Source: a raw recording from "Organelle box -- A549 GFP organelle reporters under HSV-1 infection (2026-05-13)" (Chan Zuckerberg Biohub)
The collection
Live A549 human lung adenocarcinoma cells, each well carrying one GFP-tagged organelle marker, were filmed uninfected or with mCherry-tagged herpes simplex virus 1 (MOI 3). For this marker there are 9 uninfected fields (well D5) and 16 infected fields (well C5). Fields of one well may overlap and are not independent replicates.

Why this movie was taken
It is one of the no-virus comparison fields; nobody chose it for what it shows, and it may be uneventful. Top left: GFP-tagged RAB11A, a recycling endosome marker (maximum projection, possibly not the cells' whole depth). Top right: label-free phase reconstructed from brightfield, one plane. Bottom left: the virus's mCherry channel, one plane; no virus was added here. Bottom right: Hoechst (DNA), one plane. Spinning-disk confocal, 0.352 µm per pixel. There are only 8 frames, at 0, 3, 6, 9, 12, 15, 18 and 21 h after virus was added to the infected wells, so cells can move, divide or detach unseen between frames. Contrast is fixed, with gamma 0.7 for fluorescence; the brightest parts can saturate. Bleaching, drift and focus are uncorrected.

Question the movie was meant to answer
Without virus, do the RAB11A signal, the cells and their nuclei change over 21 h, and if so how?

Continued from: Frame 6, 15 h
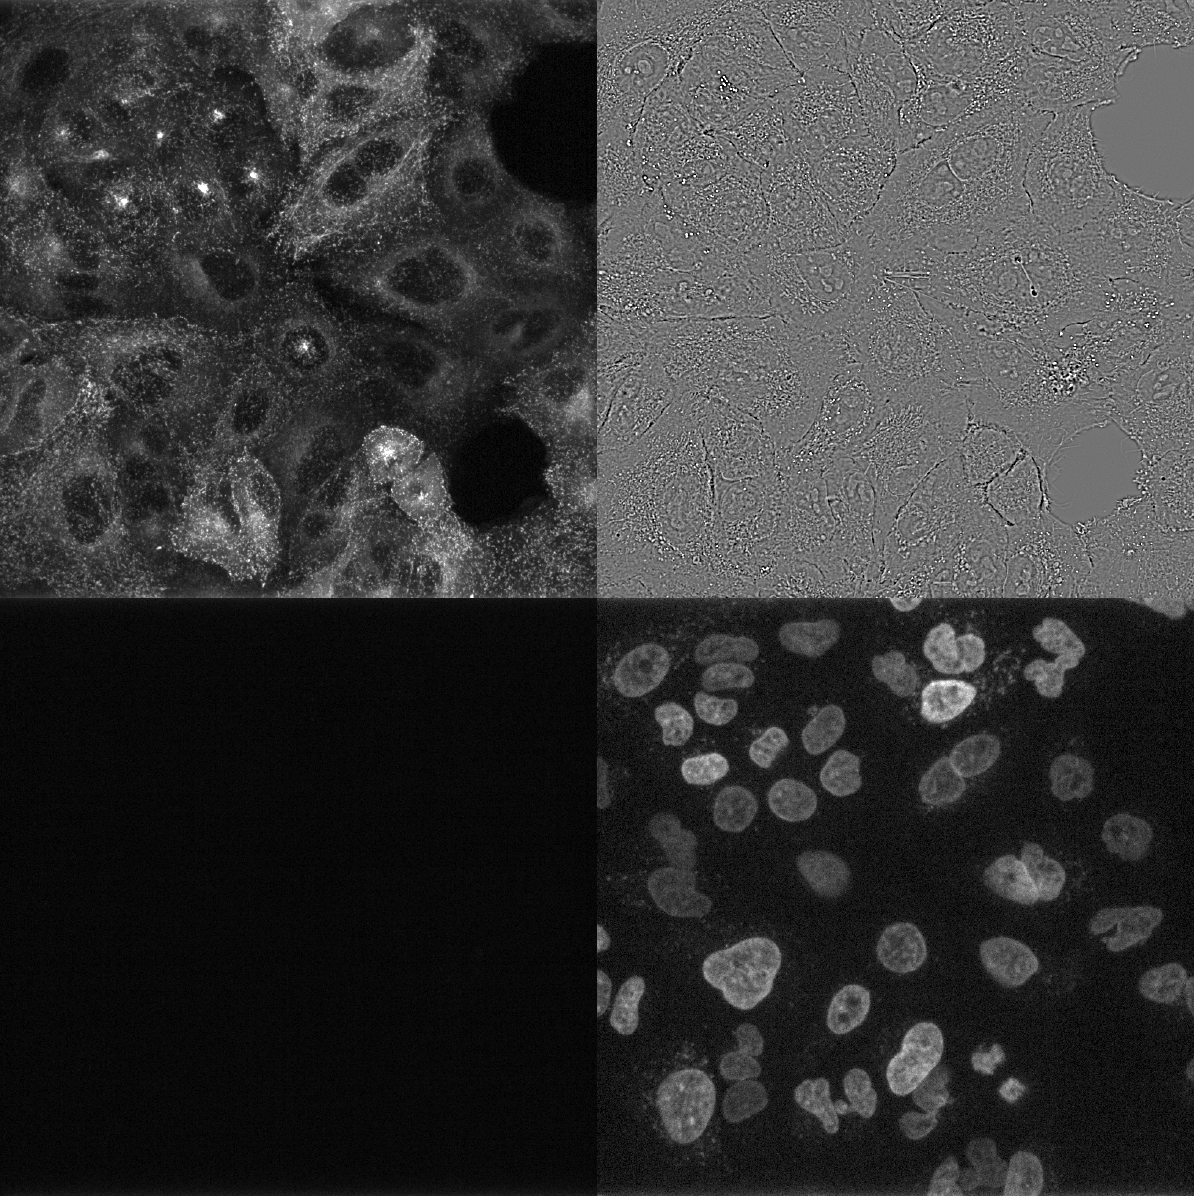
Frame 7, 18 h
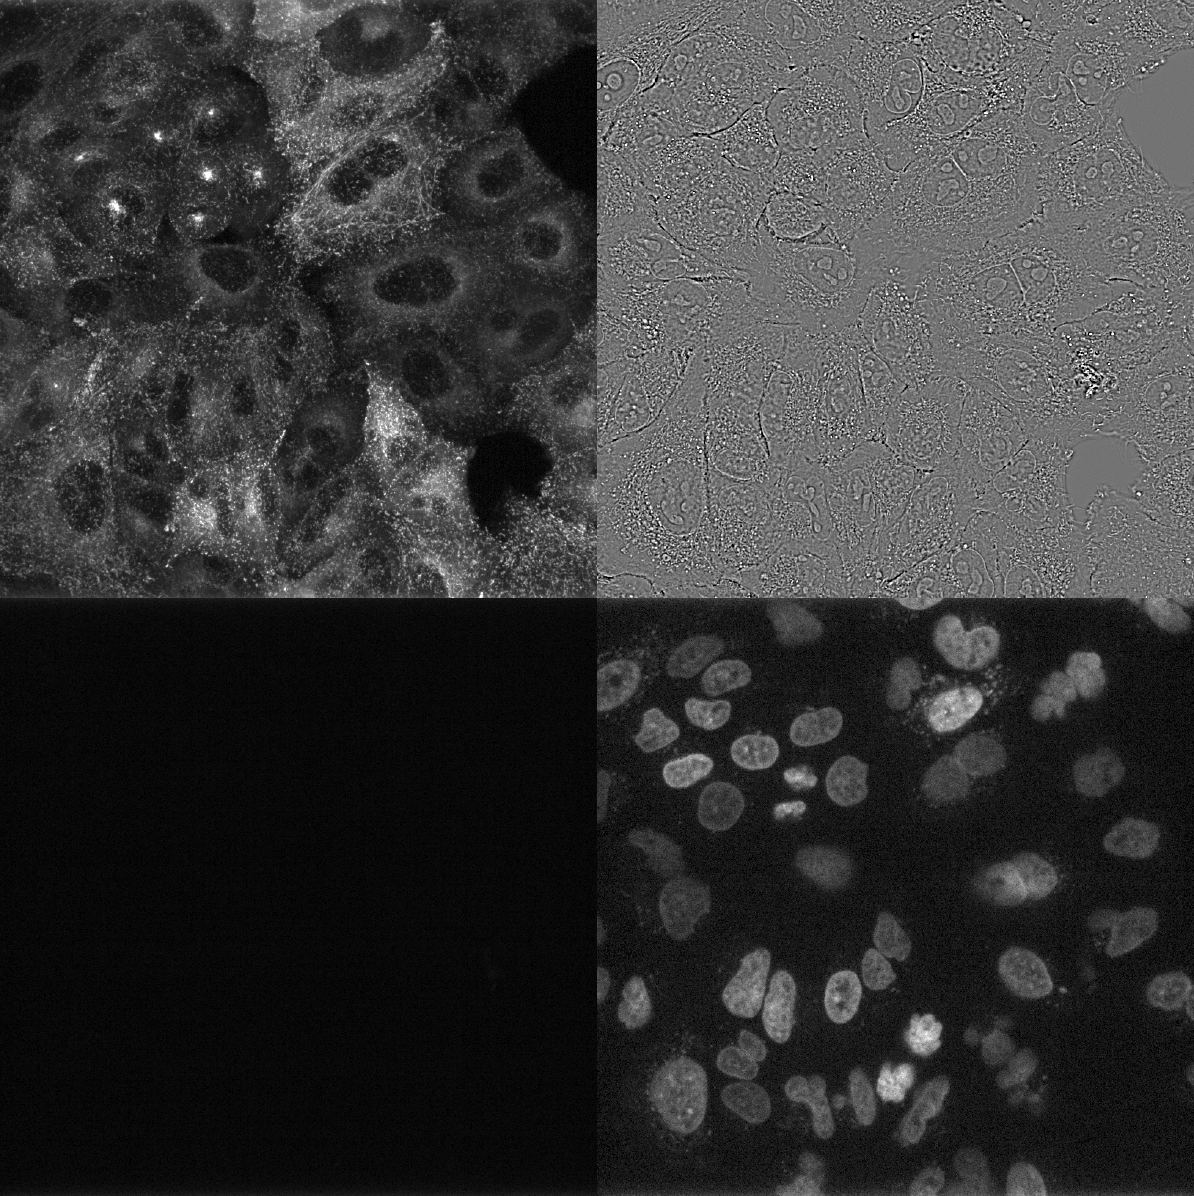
Three cells completed division in this interval, and a fourth is caught in late anaphase or telophase in the compact-spot group. Its two bars of condensed chromatin lie about 11 µm apart, and each has a RAB11A focus roughly 2 µm beyond its outer side, where the spindle poles should lie. In HeLa cells, the RAB11 effector FIP3 is diffuse at metaphase and moves onto membranes at the centrosomes from anaphase [PMC3310825]. Here the compartment has likewise gathered, or stayed, at the poles before the nuclei re-form, earlier than the 15 h daughters suggested.

The mid-sheet cell that formed a cluster by 15 h now has two smaller nuclei and no comparable focus. Like the left-edge cell before it, it probably compacted its RAB11A before mitosis and then dispersed it.

A large lobed nucleus has become two elongated ones. A bilobed one has given way to two bright, clumpy nuclei, probably still decondensing, with streaks of RAB11A between them where the intercellular bridge would lie. The RAB11A-rich daughters near the lower hole have flattened, and their nuclei look dim and broken into several lobes, suggesting faulty segregation or reassembly. The upper-right gap has narrowed by about a third and the lower hole by two-fifths; mCherry stays empty.

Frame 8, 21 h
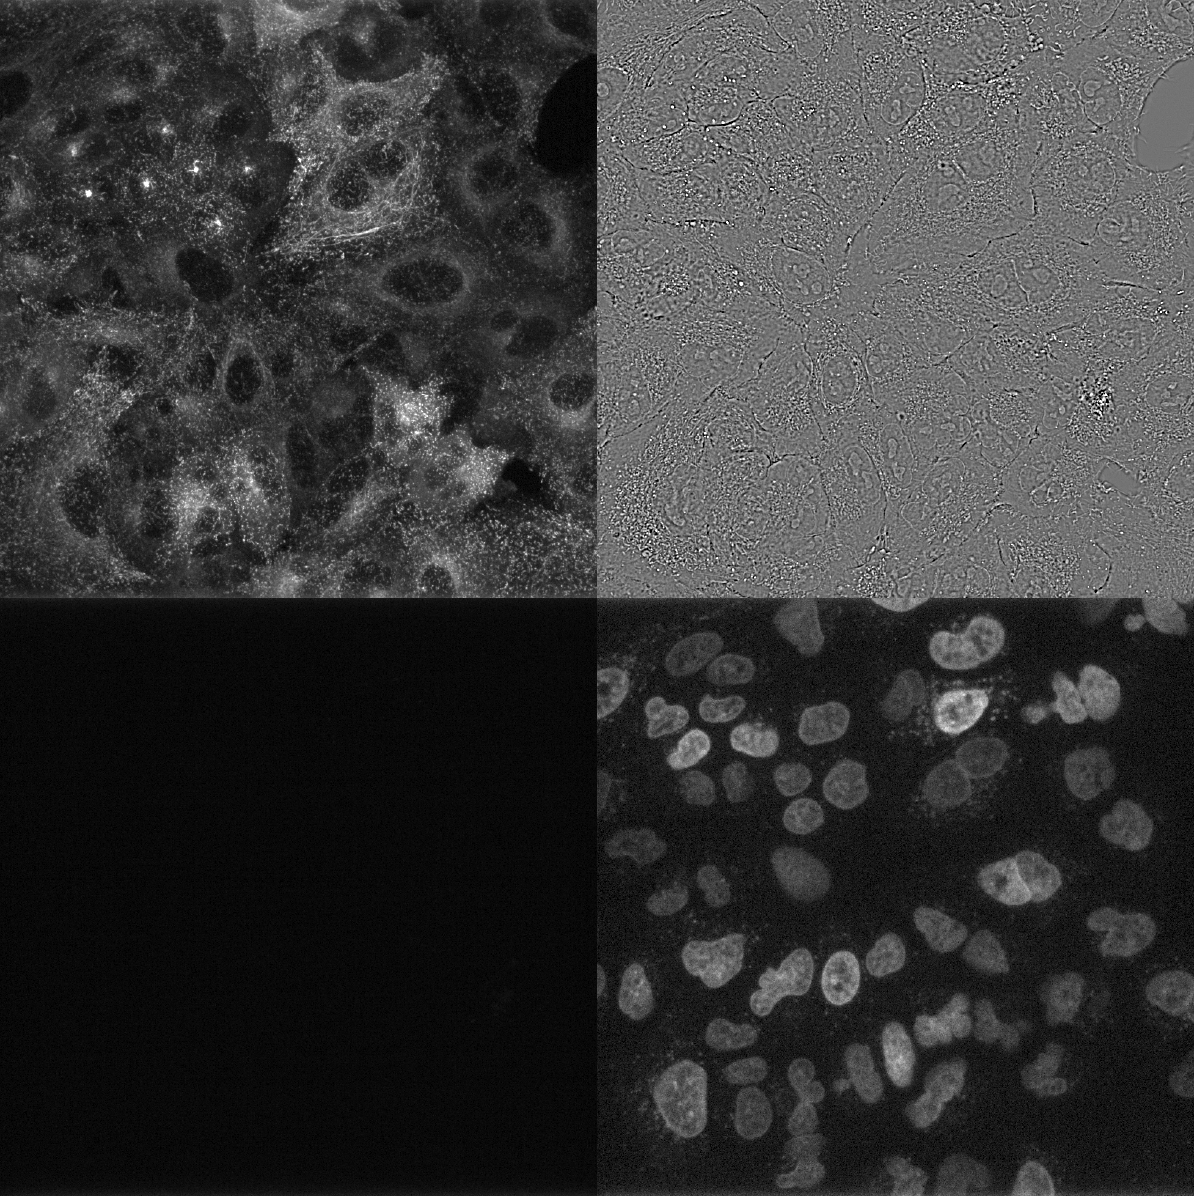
The telophase cell has finished division: its chromatin bars are now two small, smooth nuclei, each keeping a RAB11A focus on its outer side amid more scattered puncta. Next to it, the cell with the brightest focus at 18 h has also divided, its round nucleus giving way to two dim ones with a focus outside each. This fits pole-associated recycling endosomes being shared between daughters, though the split itself fell between frames. A larger nucleus below also became two.

Two further divisions are probable. In the lower sheet, a small bilobed nucleus has been replaced by two separate nuclei with a new border between them. Near the lower hole, a single large nucleus has been replaced by two smaller ones, with RAB11A-rich cells pushing in between. No mitotic figure is caught in this frame.

The clumpy pair has decondensed into one smooth and one lobed nucleus, supporting recent mitosis. RAB11A-rich cells have nearly sealed the lower hole, and the upper-right gap has narrowed.

Without virus, then, this field shows division, migration and persistent nuclear irregularity, with RAB11A shifting cell by cell around mitosis rather than changing uniformly. mCherry stays empty.

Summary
RAB11A marks recycling endosomes that return membrane and receptors to the surface; in other cells, microtubules and motors position them around centrosomes. Here, spread A549 islands at 0 h became a nearly continuous sheet by 21 h through migration and division. Islands joined by 6 h, and the lower hole shrank in every interval, from about 3,200 µm² to 1,700 at 12 h and under 100 at 21 h. I count roughly 40 nuclei at first and 60 at the end, in line with about 20 probable divisions, although cells also cross the field edges. Each marker-positive cell kept puncta, a compact juxtanuclear focus, or both. A metaphase cell at 3 h had diffuse signal; its probable daughters had foci at 6 h. Two cells gathered RAB11A over a round nucleus one frame before dividing. New daughters carried clusters at 15 h, and a telophase cell had foci at its poles at 18 h. RAB11A therefore probably compacts before mitosis in some cells, disperses early in mitosis and is partitioned at the poles, as reported for its effector FIP3 in HeLa cells [PMC3310825]. The interval division counts are too small to show a trend. Several lobed or paired nuclei persisted.

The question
The movie answers partly. Cells clearly change: compare 0, 6 and 21 h for spreading, gap closure and crowding. Nuclei divide in every interval (clearest at 3, 15, 18 and 21 h). Many look dimmer late, as in other uninfected fields of this well, and the small ones are often recent daughters; I find no clear shrinkage of well-separated nuclei. Irregular ones are present from 0 h, so lobing alone cannot indicate infection. RAB11A changes cell by cell, with foci and dispersed puncta coexisting from 0 to 21 h; mean signal stays level and I see no sheet-wide redistribution. Only the brightest RAB11A signal fades, here and in two other uninfected fields, and bleaching, focus and saturation prevent conclusions about amount. mCherry stays empty, whereas it rises clearly in an infected field. One field at 3 h intervals gives neither well-to-well variation nor reliable division rates.

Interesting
First, compact RAB11A foci stay concentrated in one neighbouring group from 0 to 21 h, despite divisions. This could be a clone with inherited trafficking or expression state; the pattern is clear, the cause a guess. Lineage tracking, a centrosome marker and sorted subclones would test it.

Second, two mid-sheet nuclei have a border running between and beyond them at 9 and 12 h, but from 15 to 21 h they abut inside a single ring of RAB11A and granules, looking in phase like the binucleate cell. The cells may have fused, or one may overlap the other. Confidence is low to moderate; membrane labelling, z-stacks and minute-scale imaging would distinguish these.

Third, the long-lived binucleate cell shows RAB11A in linear arrays, hinted at 6 to 9 h, clear from 12 h and with bright strands at 21 h. These could be tubular endosomes or vesicles aligned on microtubules. The strands are fairly clear, but a link to binucleation is speculative. Tubulin co-imaging, nocodazole, and comparison across many mono- and binucleate cells would test it.

